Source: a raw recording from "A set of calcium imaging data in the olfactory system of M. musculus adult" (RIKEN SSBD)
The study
The dataset holds two-photon GCaMP recordings from the olfactory system of living adult mice (sensory neurons, their axon terminals, and mitral/tufted cells), comparing activity during nasal airflow and during odors at several dilutions.

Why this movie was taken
It is one trial of a series, not chosen for what it shows, and may be uneventful. A tracheotomized mouse receives artificial sniffing (inferred, one cycle per 0.6 s) and valeraldehyde 1:100 (inferred from the file label) for 12 s. Onset near 55 s is inferred, not recorded; that would put the end near 67 s. GCaMP3 reports calcium in mitral/tufted cells, inferred to be dendrites in glomeruli. Both panels show the same 290 x 24 µm strip, 0.66 µm per pixel. Top: fluorescence in gray, lightly smoothed. Bottom: dF/F against the mean of 48-53 s, blurred by 4 µm; black no change, red +30%, yellow +80%, white +150% or more, blue -25%, cyan -50%. The 252 frames, 0.111 s apart, each average 3 scans and cover 48.0-75.8 s of an 81 s recording. Motion and bleaching are uncorrected and detector offset is not subtracted. The narrow strip shows little of the surrounding tissue.

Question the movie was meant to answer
Does mitral/tufted cell calcium change around the odor exposure or with the sniff cycle, and if so when, where and in which direction?

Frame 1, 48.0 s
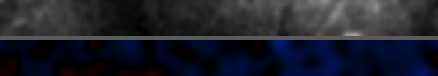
Mitral and tufted cells, the output neurons of the olfactory bulb, are at or slightly below their pre-odor calcium average here. Each typically sends an apical dendrite into one glomerulus, where axons from sensory neurons sharing a receptor release glutamate onto its tuft. Depolarization opens calcium channels, and GCaMP3 reports the rise, lagging the spikes by a few tenths of a second. Periglomerular and short-axon cells supply inhibition, so an odor can raise calcium in some glomeruli and lower it in others. Because airflow alone can drive sensory neurons, partly through mechanosensitivity, artificial sniffing may pace these dendrites even without valeraldehyde, which should arrive near 55 s.

The strip probably crosses parts of two or more glomeruli: two stretches of labelled neuropil flank a dim zone with little indicator, and the brighter stretch contains oblique streaks that look like dendrites. That brighter neuropil sits modestly below its 48-53 s mean, while small positive patches lie mostly over dim tissue, where noise weighs heavily. The dip could be the trough of a sniff-locked rhythm, but brain motion or a slow drift would look similar, and one frame cannot separate them. No odor response is expected yet.

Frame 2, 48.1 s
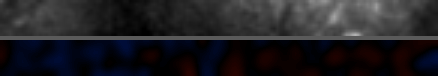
Mitral and tufted tufts in the brighter neuropil return to their pre-odor calcium average within a single 0.11 s step, from about 4% below the mean to about 1% above, while the dimmer labelled neuropil at the other end stays about 2% below. If this is calcium, tufts in one glomerulus may be leaving a sniff-cycle trough while their neighbours are not, as could happen where airflow drives only some receptor types or reaches them at different moments. The rise is small, but it is shared by a stretch some 70 µm long, over which pixel noise largely averages out, so it is unlikely to be noise alone.

Movement is possible but not favoured: the oblique dendrite-like streaks shift by less than half a micrometre and keep their contrast. A slight change of focus could still lift the whole stretch. The earlier dip cannot yet be called a rhythm; that would take a repeat about every 0.6 s. Valeraldehyde is not expected for another 7 s.

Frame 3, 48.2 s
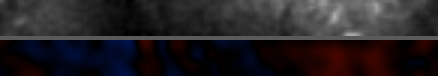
Mitral and tufted dendrites in the brighter neuropil now sit about 4% above their pre-odor calcium average. They have climbed for two steps in a row, from about 4% below the mean through about zero to this mild excess within 0.2 s. The gain spreads across most of this stretch instead of forming scattered patches, which makes pixel noise a weaker explanation than before. The oblique streaks keep nearly the same outline in this step, so a sideways shift is less convincing too, though a small focus change could still brighten the whole stretch.

A shared rise is what tufts in one glomerulus would show if an airflow-driven volley from their sensory axons depolarized them together, perhaps reinforced by electrical coupling between sister cells. The dimmer neuropil at the other end stays about 3% below its mean, so any such drive looks local or differently timed. A fall followed by another rise about 0.6 s after this one would favour sniff-locking. Valeraldehyde is still not expected.

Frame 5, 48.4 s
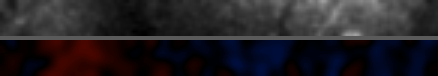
The two stretches of labelled neuropil trade places. Mitral and tufted tufts in the dimmer stretch, about 3% below their pre-odor average at 48.2 s, climb to about 5% above it, while the brighter stretch loses its 4% excess and ends about 1% below. The dimmer tufts thus reach their high point about 0.2 s after the brighter ones. Neighbouring glomeruli could follow each other like this if airflow excites their sensory axons at different sniff phases, as other work on the bulb has described.

The speed of the fall does not rule out calcium. Only about four points are lost, and a small modulation riding on resting calcium does not need GCaMP3 to clear a large transient. Movement is still a rival, because the dendrite-like streaks soften and shift by about 1 µm in the last step. A tilt or focus change could dim one end and brighten the other. Sniff-locking remains unproven until the sequence repeats, and no odor is expected yet.

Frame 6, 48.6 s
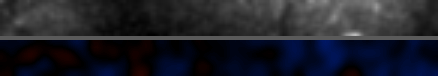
Mitral and tufted tufts in the dimmer neuropil fall from about 5% above their pre-odor average to about 1% below it in one 0.11 s step, while the brighter stretch sinks a little further, to about 4% below. Both being low now does not conflict with airflow driving them at different phases. The dimmer tufts peaked about 0.2 s after the brighter ones, which is a lag within the cycle and not strict alternation, so part of each sniff should find both near their troughs. The dimmer excess lasted only one frame, so it is thin evidence by itself, and the streaks sharpen in the same step, which leaves room for a small focus change.

The brighter neuropil has now gone low, high and low again, from -4% to +4% and back, in about 0.6 s, one inferred sniff cycle. That timing suits airflow-driven glutamate release onto these tufts, but a single cycle cannot exclude rhythmic motion. Valeraldehyde is still about 6 s away.

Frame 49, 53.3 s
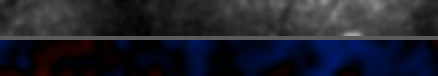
Airflow alone is pacing the mitral and tufted tufts. Over the nearly 5 s to 53.3 s the brighter neuropil rises and falls about every 0.6 s, roughly eight cycles in a row, by about 7% from trough to peak, and it is now in a trough about 5% below the mean. The dimmer neuropil carries a weaker rhythm of about 3% that crests about 0.16 s later in each cycle. The likely source is sensory neurons excited by each artificial sniff, partly through mechanosensitivity. Activity locked to airflow without added odor is well described in bulb output neurons (PMC7378796). A lag between the two stretches would follow if their receptor types or output cells respond at different sniff phases.

Tissue movement is a poor main explanation. The dendrite-like streaks shift by less than 1 µm and only weakly in step with the rhythm, although a small focus oscillation is not excluded.

The resting level itself has not drifted, which leaves a usable reference for valeraldehyde, inferred to arrive about 1.7 s from now.

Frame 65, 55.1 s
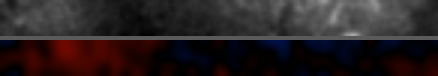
The airflow rhythm carries on up to the inferred odor onset. Mitral and tufted tufts in the brighter neuropil crest at about 53.6, 54.2 and 54.9 s, each time 5-7% above their pre-odor average, and are back at about the mean now. Tufts in the dimmer neuropil rise from about 1% to 7% above theirs between 54.9 and 55.1 s, spilling slightly into the neighbouring dim zone. Valeraldehyde is inferred to start about now, but this dimmer rise cannot yet be called an odor response: it comes about 0.2 s after the brighter crest, close to its usual place in the sniff cycle, though it is at the upper end of the earlier excursions.

The order, brighter then dimmer, is the one that has held through the pre-odor period. It fits airflow exciting two sets of sensory axons in sequence, or two populations of output cells responding at different sniff phases. A rise far larger than this, or one outlasting a sniff, would point to odor.

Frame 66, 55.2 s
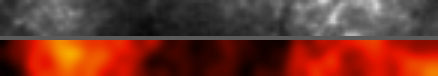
Mitral and tufted dendrites in both labelled stretches now raise their calcium together, probably the first response to valeraldehyde. Within one 0.11 s step, the dimmer neuropil climbs from about 7% to an average of 40% above its pre-odor level, and the brighter stretch from near zero to about 27%, with a stronger patch near 45% at its outer edge. The airflow rhythm before odor never carried either stretch beyond about 7%.

The likely cause is a synchronized glutamate volley from odor-activated sensory axons, depolarizing the tufts enough to spike and open calcium channels. The zone between them gains only about 6%, so a global brightness change is unlikely, although unsubtracted detector offset would mute a small rise there. The dendrite-like streaks brighten and sharpen in place, so a focus shift may contribute but hardly explains gains this large at both ends.

The small rise at 55.1 s in the dimmer neuropil fell near its usual sniff phase, so airflow could account for it, with or without the first trace of odor. Persistence beyond one sniff remains the test.

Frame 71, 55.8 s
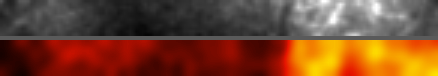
Mitral and tufted dendrites in the two labelled stretches now part ways after their shared rise. Tufts in the brighter neuropil average about 68% above baseline at 55.3 s, peak near 86% at 55.4 s, and ease to about 58% by 55.6-55.8 s. The dimmer stretch peaks one step earlier, near 50% at 55.3 s, and falls to about 18%. The dendrite-like streaks brighten without changing outline and the active border stays sharp, so calcium entry explains this far better than motion.

Valeraldehyde probably drives the brighter glomerulus more strongly through its receptor type; the dimmer one may get a briefer volley or stronger periglomerular inhibition. Its decline over about 0.5 s suits GCaMP3 decay after spiking stops. A low-response wedge within the brighter stretch includes a small profile that is already very bright at rest; high resting fluorescence there would dilute the fractional change.

The intervening zone, about 6% up at 55.2 s, reached 22-24% before fading, perhaps from sparse dendrites or out-of-focus light. Only one inferred sniff has passed, so the next should show whether each tuft is driven again.

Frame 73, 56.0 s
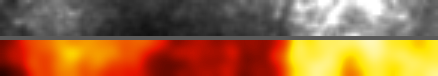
Mitral and tufted cells in both glomerular stretches are driven a second time, so the response has outlasted one inferred sniff and passes the test set at 55.2 s. Both tufts turn upward together at 55.9 s, about 0.7 s after the first joint rise and close to one 0.6 s cycle. Each inhalation probably brings a fresh glutamate volley from valeraldehyde-activated sensory axons.

The brighter neuropil climbs from about 59% to an average of 97%, above its first peak of 86%. It started from calcium signal that had not yet decayed, so summation in slow GCaMP3 could explain the gain without stronger input, though a growing odor concentration could too. The dimmer stretch, which had fallen back to about 18%, rises to about 52%, matching its first peak of 50%; any inhibition there has not blocked renewed drive.

The wedge again gains less, about 70% at its base, in the same place. It holds a small profile that is among the brightest at rest, so weak labelling is unlikely; a high resting level, or a process that valeraldehyde drives less, fits better.

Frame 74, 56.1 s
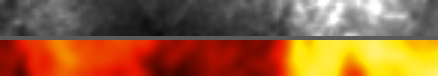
Mitral and tufted tufts in both glomerular stretches are already passing the peak of their second response. Both peaked at 56.0 s and each has lost about 11 points in one 0.11 s step: the brighter tufts ease from about 97% to 86% above baseline and the dimmer ones from about 52% to 41%. The dimmer tufts lose the larger share of their response, about a fifth against a tenth. After the first volley they had also peaked one step earlier, but this time the peaks coincide, so a regular lead by the dimmer glomerulus is not established. Briefer sensory input or earlier periglomerular inhibition could speed its relative decline; so could weaker spiking, leaving less calcium to clear.

The low-response wedge stays in place and falls along with the tissue around it. The dendrite-like streaks change outline slightly, so small tissue movement may contribute to this local detail. The intervening zone stays weakly positive, near 18-21%, and gives no sign of a separate response. A further dip in both stretches before the next rise would strengthen sniff-locking.

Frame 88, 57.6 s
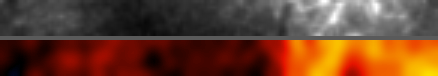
Mitral and tufted cells in both glomerular stretches are still driven in pulses by valeraldehyde, but their responses shrink on different schedules. The dimmer tufts lose nearly half their peak in a single sniff, from about 52% above baseline in the second pulse to 29% at 56.6 s, then 25% at 57.2 s. The brighter ones step down gradually, from 97% to 86% and then 75%. Sensory-neuron adaptation, presynaptic inhibition of their terminals or periglomerular inhibition could each cause this; the abrupt drop in the dimmer glomerulus would suit inhibition recruited by the first volleys, but that is a guess. The decline also weakens the idea in the 56.0 s note that odor concentration was still growing.

Both stretches then dip together by 57.5 s, to about 37% and 10%, and the brighter one turns up again at 57.6 s, to about 52%. That turn comes about 2.4 s, or four inferred sniffs, after the first joint rise, so sniff-locking during odor is now well supported. The dimmer tufts have barely turned. The streaks and low-response wedge stay in place.

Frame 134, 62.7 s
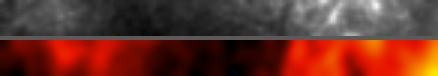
Valeraldehyde still drives mitral and tufted cells on each sniff, and the two glomerular stretches have adapted at different rates. Peaks in the brighter neuropil slide steadily from about 68% above baseline at 57.7 s to 43-44% at 62.5 s, and the troughs from about 37% to 21%. The dimmer tufts have settled already: every pulse since 57.6 s peaks near 24-30% over troughs of about 6-12%, and the latest, at 62.6 s, reaches 30%.

A fall in odor concentration or bleaching alone would probably weaken both together. More likely, sensory-neuron adaptation or presynaptic inhibition builds up slowly in the brighter glomerulus, where odor drive was greater, while the dimmer one finished adjusting within its first few sniffs. Decline is uneven even in the brighter stretch: dendrites at its outer edge still reach about 77%, perhaps because they belong to different cells.

Both stretches turn upward at 62.5 s, about twelve inferred sniffs after the first joint rise, so locking persists. The dimmer tufts now crest slightly after the brighter ones.

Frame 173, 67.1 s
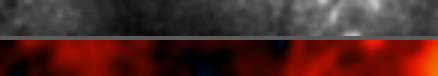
Mitral and tufted cells still follow each sniff late in the inferred valeraldehyde pulse, with only modest further decline. The latest cycle takes the brighter tufts from about 13% above baseline to 37% and back to 16%, against peaks of 43-44% near 62.6 s. The dimmer ones peak at about 23%, within the 23-27% of their other pulses since 63 s. Most adaptation in the brighter glomerulus therefore came early, leaving a smaller pulsed response. The upturn at 66.6 s falls about nineteen inferred sniffs after the first joint rise.

The brighter tufts lead slightly: they fall from 66.8 s, while the dimmer ones hold near their peak until 66.9 s. Over these cycles the lead is about 0.04 s, against about 0.16 s in the airflow rhythm before odor. Odor therefore seems to pull the dimmer tufts' response earlier in the sniff, as stronger receptor drive would if it brought sensory axons to threshold sooner.

Odor should end about now, but the present low is close to the 66.5 s trough and cannot show offset. A missing or weaker next rise would.

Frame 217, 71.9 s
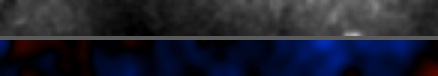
Mitral and tufted cells lose their odor response as the inferred valeraldehyde pulse ends. The rise due near 67.3 s never comes: the brighter tufts fall from about 16% above baseline at 67.0 s to zero by 67.4 s and about 6% below by 68 s, where they stay, 5-9% down, to 71.9 s. The dimmer tufts undershoot too, by 4-5% until about 68.5 s, then return to within about 1% of their average by 71 s.

The airflow rhythm survives, at its pre-odor phases, but in the brighter tufts it swings only about 1.4%, against 7-8% before odor; the dimmer swing, about 2.4%, has changed less. Low resting calcium together with weak airflow drive in the glomerulus that responded more suggests adapted sensory neurons. Lingering inhibition or after-hyperpolarization could add to it.

The deficit is deepest, 10-14%, along the dendrite-like streaks. In-plane drift under 1 µm would explain only about 1%; slow focus drift or bleaching is harder to exclude. One corner of the outer edge keeps about 7% excess, perhaps weak continuing activity. Recovery toward baseline would favour suppression over bleaching.

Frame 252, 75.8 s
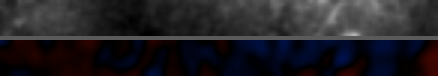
Mitral and tufted cells stay without odor-sized pulses almost 9 s after the inferred end of valeraldehyde, so the large sniff-locked responses really did depend on odor. What remains is the airflow rhythm, growing back. In the brighter tufts its swing averages about 3%, up from 1.4% in the previous few seconds but still under half the 7-8% seen before odor. The dimmer tufts swing about 4%, as much as before odor, and again crest about 0.16 s after the brighter ones, staying within about 5% of their baseline.

The last change, from about 8% below baseline at 75.6 s to 2% below at 75.8 s, is one limb of this rhythm and not a lasting recovery. Beneath it the average deficit has eased only slightly, from about 7% to 5%. A level and a rhythm that recover together favour waning adaptation of sensory input over bleaching, although slow focus drift could still add to the deficit.

The corner of the outer edge keeps its small excess, about 7%; its persistence makes weak ongoing activity or drift likelier than residual calcium, which should have cleared by now.

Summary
Sensory axons sharing a receptor converge on a glomerulus and release glutamate onto mitral and tufted dendrites, whose depolarization admits the calcium GCaMP3 reports. Two stretches of labelled neuropil, probably different glomeruli, first followed airflow alone: the brighter rose and fell by 7-8% every 0.6 s, the dimmer by 3-4% about 0.16 s later. Both jumped at 55.2 s. On average the brighter reached 86% at 55.4 s and 97% at 56.0 s; the dimmer reached 50% and 52%. Pulses then recurred on every sniff. The dimmer fell to 29% by its third pulse and stayed at 23-30%; the brighter declined over several seconds to 37%. The last pulse came at 66.7 s, and the response was lost over about half a second after 67 s. Both then dipped below baseline: the dimmer recovered by 71 s, while the brighter stayed 5-7% low with a weakened airflow rhythm.

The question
Yes, for both odor and sniff cycle. Calcium rises in both stretches from 55.2 s, most strongly in the brighter one, and is lost soon after 67 s, matching the inferred 12 s valeraldehyde pulse. It follows the 0.6 s cycle before, during and after odor (frames around 48.0-55.1, 55.2-67.1 and 71.9-75.8 s), though no sniff trace confirms absolute phase. In-plane shifts are below about 1 µm and only weakly rhythmic, so motion is a poor main cause; a focus contribution is not excluded. Calcium falls below baseline after odor, longest in the brighter stretch. Three repeat trials of the same odor in this field show the same rhythm, peaks, adaptation and undershoot. They are no substitute for blank trials or other animals.

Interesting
1. Both glomeruli lost over half their peak response, but the dimmer did so within its first few sniffs and the brighter with a time constant near 3 s. In related work, habituation in glomeruli came mainly from the sensory neurons (PMC4585128). I am confident of the difference, not its cause; imaging sensory terminals alongside dendrites, with and without GABA-B blockade, would test it.

2. In the brighter tufts the airflow rhythm fell from 7-8% to about 1.4% after odor and regrew to about 3%, as the deficit eased from 7% to 5%. Reduced sensory drive would explain both, and suppressed mitral/tufted calcium usually accompanies reduced glutamate input (PMC8059884). Confidence is moderate; longer recovery and a calcium-insensitive reference would help.

3. Odor shortened the dimmer stretch's lag from about 0.16 to 0.04 s, and the lag returned afterward. Stronger drive may advance its sniff phase; the resting lag could reflect receptor type or different mixes of mitral and tufted cells, which lock to different phases (PMC7378796). Confidence is fairly high for the shift, low for its cause; varying concentration and flow would test it.

4. Outer-edge dendrites stayed strong late, near 60%, and part of that edge kept a 7% excess, while a wedge containing a brightly resting profile gained less. Different cells or resting labelling could explain this; sparse labelling could trace them.

